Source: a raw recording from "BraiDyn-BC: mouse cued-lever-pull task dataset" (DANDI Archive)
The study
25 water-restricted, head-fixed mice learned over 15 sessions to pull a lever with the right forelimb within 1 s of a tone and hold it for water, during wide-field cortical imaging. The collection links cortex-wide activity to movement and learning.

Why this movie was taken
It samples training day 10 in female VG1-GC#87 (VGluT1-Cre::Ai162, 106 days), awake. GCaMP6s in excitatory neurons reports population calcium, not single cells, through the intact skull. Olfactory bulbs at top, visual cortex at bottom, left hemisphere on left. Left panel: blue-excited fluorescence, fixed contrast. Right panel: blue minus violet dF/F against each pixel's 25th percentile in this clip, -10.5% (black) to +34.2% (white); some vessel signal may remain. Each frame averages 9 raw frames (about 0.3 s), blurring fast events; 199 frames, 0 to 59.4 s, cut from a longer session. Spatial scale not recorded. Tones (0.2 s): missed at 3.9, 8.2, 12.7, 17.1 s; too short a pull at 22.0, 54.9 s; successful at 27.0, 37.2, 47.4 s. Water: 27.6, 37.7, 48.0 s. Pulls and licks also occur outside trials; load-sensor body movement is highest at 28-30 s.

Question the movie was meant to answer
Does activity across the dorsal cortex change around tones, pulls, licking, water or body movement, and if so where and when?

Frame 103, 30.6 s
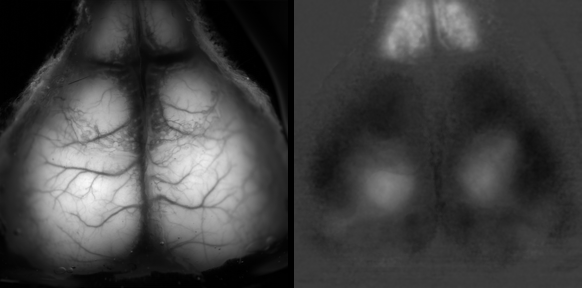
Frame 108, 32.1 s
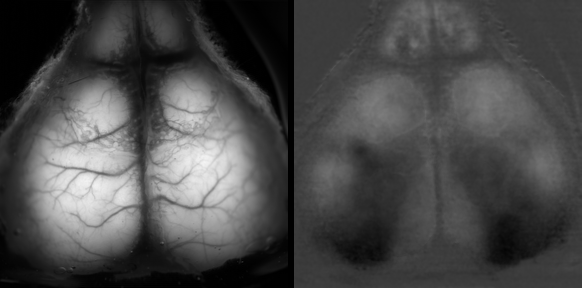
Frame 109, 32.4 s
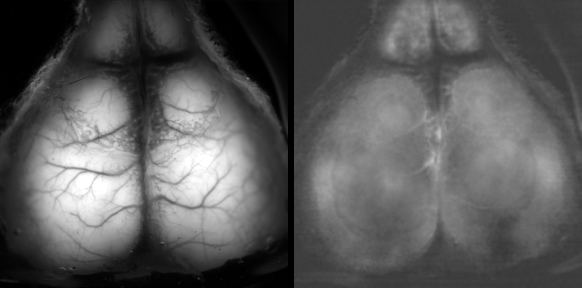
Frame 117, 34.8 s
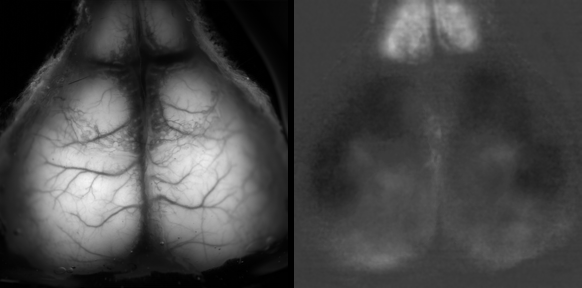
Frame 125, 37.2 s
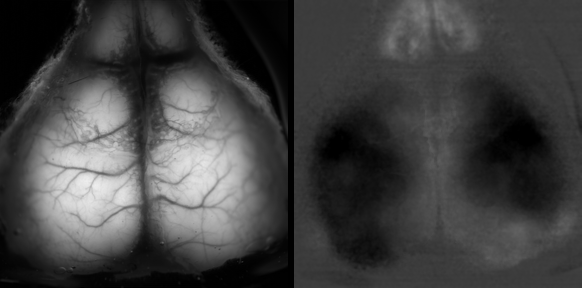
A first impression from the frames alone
The midline sinus flare follows licking and not body movement, and its contrast stays changed afterwards. The strongest body movement (28-30 s) and the rewarded pull at 27.5 s leave the sinus dark relative to cortex at 28.8-30.6 s. Every lick bout from 32.4 s brings a bright sinus, and the flares at 43.2, 47.7 and 55.2 s are stronger than those at 32.4 and 37.5 s. Between bouts the sinus then stays brighter than neighbouring cortex (34.8, 40.5, 45.9, 50.7 s), the reverse of 0-27 s. This natural separation argues against general motion. Tongue or jaw movement may displace the brain, raise venous pressure or change head venous outflow, and leave a lasting vascular or positional change. Part of the later contrast could come simply from darker cortex.

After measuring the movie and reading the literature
Midline brain vein brightens during licking and struggling
In most but not all lick bouts, and also in a few movements without licking, the big vein along the middle of the mouse brain briefly looks brighter, probably because it briefly holds less light-absorbing blood.

Exclusive coupling to licking came out against the first reader. In the same mouse at rest (rec_16131111), one vigorous movement bout without spout contact gives a sinus flare of 34-38 points, and the main movie has a lick-free flare at 28.2 s, between the stills the reader chose. Jaw movement was not recorded in the material available, so hidden licking or chewing cannot be excluded.

What is seen: the sagittal sinus, normally a dark trough, brightens in 7 of 8 lick bouts of the main movie, by 25-46 points more than flanking cortex in raw blue light. Across six movies from four mice, 34 of 45 lick bouts and 5 of 21 lick-free pulls exceed a common threshold. Licking therefore predicts flares better than pulling, but is neither sufficient nor necessary. The effect is faint in rec_16130719.

The later contrast is a real sinus change in this clip: raw sinus is 12-18% above its 0-27 s level while flank is steady. It does not generalise as a consequence of licking: 0 of 5 other movies show a persisting step after lick bouts, whereas a smaller after-change follows the lick-free movement in rec_16131111 and fades over about 15 s. Darker cortex adds to the apparent reversal.

The mechanism is inferred. Filling of a vessel-shaped trough, with an estimated 45-51% violet rise at 43.2 s, favours less absorbing blood. Violet was reconstructed from blue and the corrected panel, so their correlation is circular and I do not use it. A damping test shows the sinus slope (0.37) well below bulb pixels of equal brightness (0.85), so dimming by the display does not explain it in the main movie; the same test is weaker in rec_16131111 (0.78 against 0.96). Axial brain motion may contribute: contrast falls with main-movie flares, and tiny hemisphere and trough shifts correlate with flares in several movies. Lateral trough motion in the main movie is under 0.1 pixel.

Averaging nine raw frames cannot invent the repeated flares, but it hides whether they precede licking. The baseline against the 25th percentile of a 60 s excerpt shapes the contrast of the right panel; the raw blue values do not depend on it. Subtraction does leave part of the bright sinus in the corrected panel, which should not be read as calcium.

Nearest opened paper: PMC11931294, where large draining veins lose haemoglobin at locomotion onset. What remains new is modest: lick bouts as a frequent trigger, seen at the sinus and left in corrected images. The passages of the source paper searched do not report it.

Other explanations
1. Axial brain motion flattening the sinus or changing focus (25%, may be the cause of the blood loss). For: contrast and hemisphere-separation correlations; PMC12119086 names licking/chewing as strong drivers of brain movement. Against: inconsistent sign of sharpness change.
2. Licking-specific tongue/jaw effect (15%). For: licking explains more than movement in task movies (bin R2 0.43-0.70 against 0.11-0.42). Against: lick-free movement bout in rec_16131111 (movement R2 0.97), flares at 28.2 s in main and 43.8 s in rec_16130748. Air licks or chewing may be missed by the spout sensor, notably at 28.2 s just after water. At rest in rec_16131128 licking (0.80) and movement (0.74) cannot be separated.
3. Lateral motion or registration error (5-10%). Against in main: trough fixed within 0.07 px. Not excluded as a contributor in rec_16130748 and rec_16131043.
4. Calcium of cortex beneath the sinus (under 5% as sole cause). Against: vessel shape, 3-4 times the flank change, violet rise. A calcium component is possible.
5. Lasting change from darker cortex alone: rejected by raw values. Slow venous, positional or arousal-related change remain unseparated.
6. Bleaching or lamp drift: unlikely, flank stable while sinus steps up.

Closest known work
PMC11931294 (opened by keyword), nearest: locomotion evokes an early haemoglobin decrease in large veins draining to the sagittal sinus and in meningeal veins; raised intracranial pressure is offered as explanation. Same: rapid apparent blood loss from midline veins with movement. Differs: locomotion, optical spectroscopy, draining veins. Left as new: lick bouts as the trigger, the sinus itself, and the residual in corrected GCaMP images.
PMC4181491 (opened): most dural vessels constrict during locomotion (-11.2%), pial vessels dilate. No licking.
PMC12119086 (opened by keyword): suspects the sagittal sinus contributes to haemodynamic occlusion; licking and chewing drive brain movement. No lick-locked sinus trace in passages read.
PMC8802326 (opened by keyword): review; locomotion and small movements raise intracranial pressure.
PMC4764666 (Gao and Drew 2016) not available. Garborg et al. 2025 known only from a reference list.

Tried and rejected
Exclusive coupling to licking: fails. Pulling alone as driver: unlikely, 5 of 21 lick-free pulls exceed threshold; my earlier 'none in rec_16131043' reading is narrowed, since 3 of 13 there pass a low 1.3-point threshold at 2.4-2.9 points, against 4.6-18.8 for licks. Lasting step as a general result of licking: absent in the other movies. Growth of flares: not supported. Violet/blue correlation as evidence: dropped as circular. Clean vein-pattern split between licking and movement: inconsistent. Searches for a lick-locked sinus signal found no direct report.

